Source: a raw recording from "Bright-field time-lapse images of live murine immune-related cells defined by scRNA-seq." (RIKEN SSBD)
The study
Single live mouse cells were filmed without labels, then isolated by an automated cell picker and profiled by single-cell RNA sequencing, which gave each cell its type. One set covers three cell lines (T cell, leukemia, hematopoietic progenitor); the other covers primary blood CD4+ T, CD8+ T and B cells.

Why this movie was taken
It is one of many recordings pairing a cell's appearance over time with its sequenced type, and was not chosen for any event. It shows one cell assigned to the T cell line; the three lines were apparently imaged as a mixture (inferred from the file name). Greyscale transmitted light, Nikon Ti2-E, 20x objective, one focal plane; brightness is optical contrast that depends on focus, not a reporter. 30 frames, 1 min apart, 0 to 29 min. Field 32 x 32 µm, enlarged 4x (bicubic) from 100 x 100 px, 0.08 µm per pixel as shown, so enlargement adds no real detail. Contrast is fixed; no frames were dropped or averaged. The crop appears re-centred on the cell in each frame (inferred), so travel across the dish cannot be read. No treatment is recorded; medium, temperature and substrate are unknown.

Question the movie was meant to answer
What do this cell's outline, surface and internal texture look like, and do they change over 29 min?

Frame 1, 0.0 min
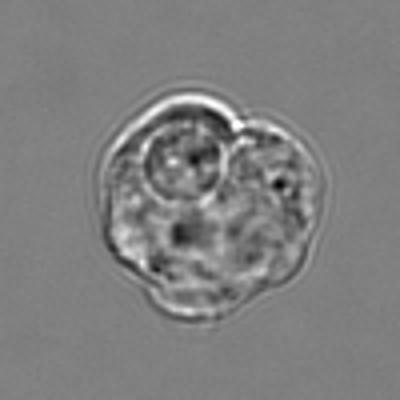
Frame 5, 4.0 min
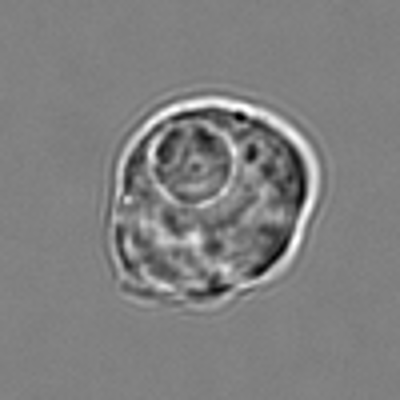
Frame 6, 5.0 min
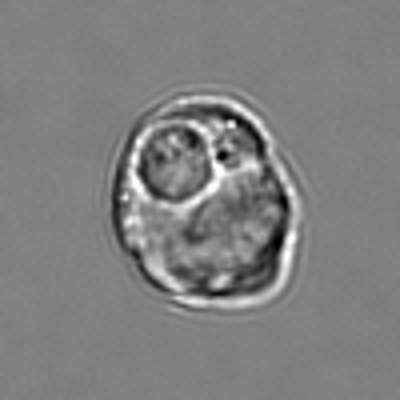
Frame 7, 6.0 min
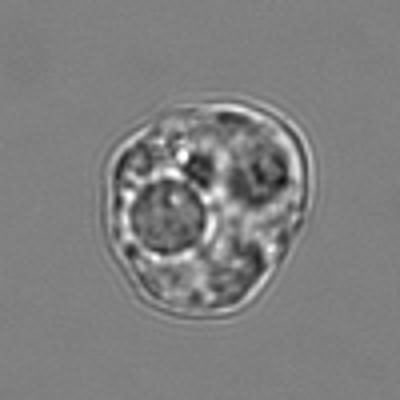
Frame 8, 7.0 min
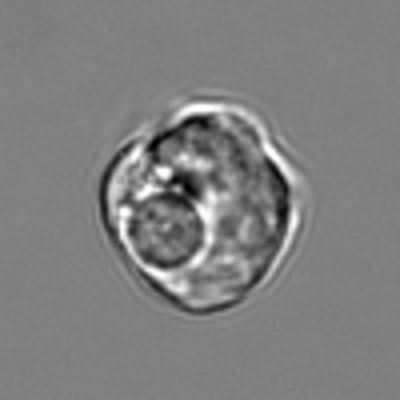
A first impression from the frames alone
A sharply bounded round body swells slowly and steadily while the cell itself does not grow. Seen: the same body recurs throughout, and its rim-to-rim width rises from about 6.1 to 6.9 µm, roughly 40% in volume if spherical. The cell's projected area shows no matching rise. The thin-rimmed frames taken alone (0, 4, 20, 22, 23, 25 min) still show later bodies larger than early ones, so halo thickening by defocus does not easily explain the trend. Known: in macrophages, macropinosomes normally shrink after uptake by losing ions and water, so sustained swelling is not the default for a fluid vacuole. Inference: water is entering a membrane-bound compartment (a vacuole with blocked ion efflux or trafficking, or an engulfed body swelling osmotically). The background does not mention such a structure, and three other T-line cells of the dataset show no comparable one.

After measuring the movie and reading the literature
A round compartment widens inside one T-line cell
In one of six filmed cells, a mouse T-line cell, a round internal body about 6 µm wide grew about 1 µm wider over 29 minutes; what it is and why it grew were not tested.

One cell of a mouse T cell line contains a round, sharply ringed body about 6 µm across. It can be measured in 26 of 30 frames and is lost or inverted in four, probably by focus.

Its inner edge widens from about 5.9 to 6.95 µm in 29 min, and an ellipse fit on near-native pixels agrees. The first reader's numbers are essentially right. If the body is a sphere, its volume rises by about half.

Could the image itself have produced this? The movie is a single plane, cropped and enlarged fourfold. A change of scale is unlikely, because the cell outline does not widen in proportion. Focus is the main risk, and rim width does rise with time (p 0.04). Yet the slope is the same in thin, medium and thick rims, and a simulated fixed sphere with such rims changes by at most 0.35 µm. Stronger defocus could inflate the edge more, but would give broader, fainter rims than any seen. Flattening along the viewing axis cannot be tested, since no z-stack exists.

That the cell itself does not grow is not established. No rise was detected, but the error includes the area the body gained.

What the body is, and why it grows, was not tested. The first reader inferred water entering a compartment. A taut sphere would need about 29% more membrane, more than stretching allows, so I think vesicle fusion supplying membrane and fluid is likelier than water alone. Against this, no fusion is visible. A small neighbour touches the body in many frames but is not shown to feed it. An engulfed cell fragment remains a serious rival: contrast could not tell a watery from a dense body, and a borderline smoothing of the interior would fit digestion or dilution.

None of five other movies, three from the same line, shows such a body persistently. The claim covers one body in one cell, possibly an unhealthy one.

The record mentions nothing of this kind and no source paper was found. The nearest paper opened shows vacuoles enlarging by fusion over tens of minutes in drug-treated glioma cells (PMC3118192). Macrophage macropinosomes shrink instead (PMC9203271), and T-cell macropinosomes are described as far smaller (PMC6954116). What remains new is one growth curve for a known kind of event in a cell with no recorded treatment. It justifies a dye and z-stack experiment and supports no mechanism.

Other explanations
1. Engulfed cell fragment or small cell in a phagosome, swelling or being digested (about 20%). For: granular interior, bright specks, rim polarity mostly like the cell edge. Against: interior texture falls only weakly (core sd rho -0.36, p 0.07; the wider interior measure rho -0.40, p 0.04). The latter leans towards dilution and so partly supports this rival. Index sign undecided (body rim vs cell-edge contrast rho -0.13, p 0.52).
2. Defocus or halo change (about 6%). For: rim width rises with time; large simulated defocus can inflate the inner edge. Against: matched-rim slopes and rim widths below the inflating range. No real through-focus series.
3. Flattening of a constant-volume body along the optical axis (about 8%). Cannot be tested in one plane; constant round outline does not exclude it. Height would have to fall by about a quarter.
4. Nucleus (below 3%). Inference from size (6 µm in a cell of about 18 µm) and position changes; no DNA stain.
5. Different bodies in different frames (below 3%). Size order nearly monotonic (rho 0.96), though identity across the gaps at 1-3 and 10 min is inferred.

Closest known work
NEAREST, opened: PMC3118192. MIPP-treated glioblastoma cells; time-lapse from 13 to 160 min shows macropinosomes fusing into larger vacuoles. Same: vacuoles enlarge over tens of minutes. Differs: drug-treated, many vacuoles, visible fusions. Left as new: only a minute-by-minute size curve of one large body in one T-line cell with no recorded treatment.
PMC4329815 (opened): review; enlargement by fusion, osmotic swelling not ruled out.
PMC9203271 (opened): macrophage macropinosomes shrink by Na+ and Cl- exit; opposite direction, other cell type.
PMC9630563 (opened): review of macropinosome shrinkage in immune cells.
PMC6954116 (opened): T-cell macropinosomes described as consistent with 0.2-1 µm; this body is about six times the upper size, which counts against a freshly formed ordinary macropinosome.
PMC8610251 (opened): PIKfyve inhibition enlarges lysosomes by coalescence in RAW cells.
PMC7822940 (not opened, abstract): vacuolar pH in cell-in-cell structures.

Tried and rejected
Index sign from rim versus cell-edge contrast: inconclusive (a first version failed through a distance-shell bug). Interior dilution: weak, borderline. Stepwise growth: one step fits much worse, two steps worse (residual sum of squares 2598 and 885 vs 737 linear); small steps below about 0.08 µm scatter remain possible, so 'steady' means no large step. Rim-peak diameter: rejected as size measure, inflates with defocus. The simulation assumed numerical apertures and an isolated sphere, and was run at one true size only, so recovery of a real size change was not simulated. First ring detector gave no output. A search on T-cell phagocytosis was refused at the limit, so literature on the engulfment rival is thin.

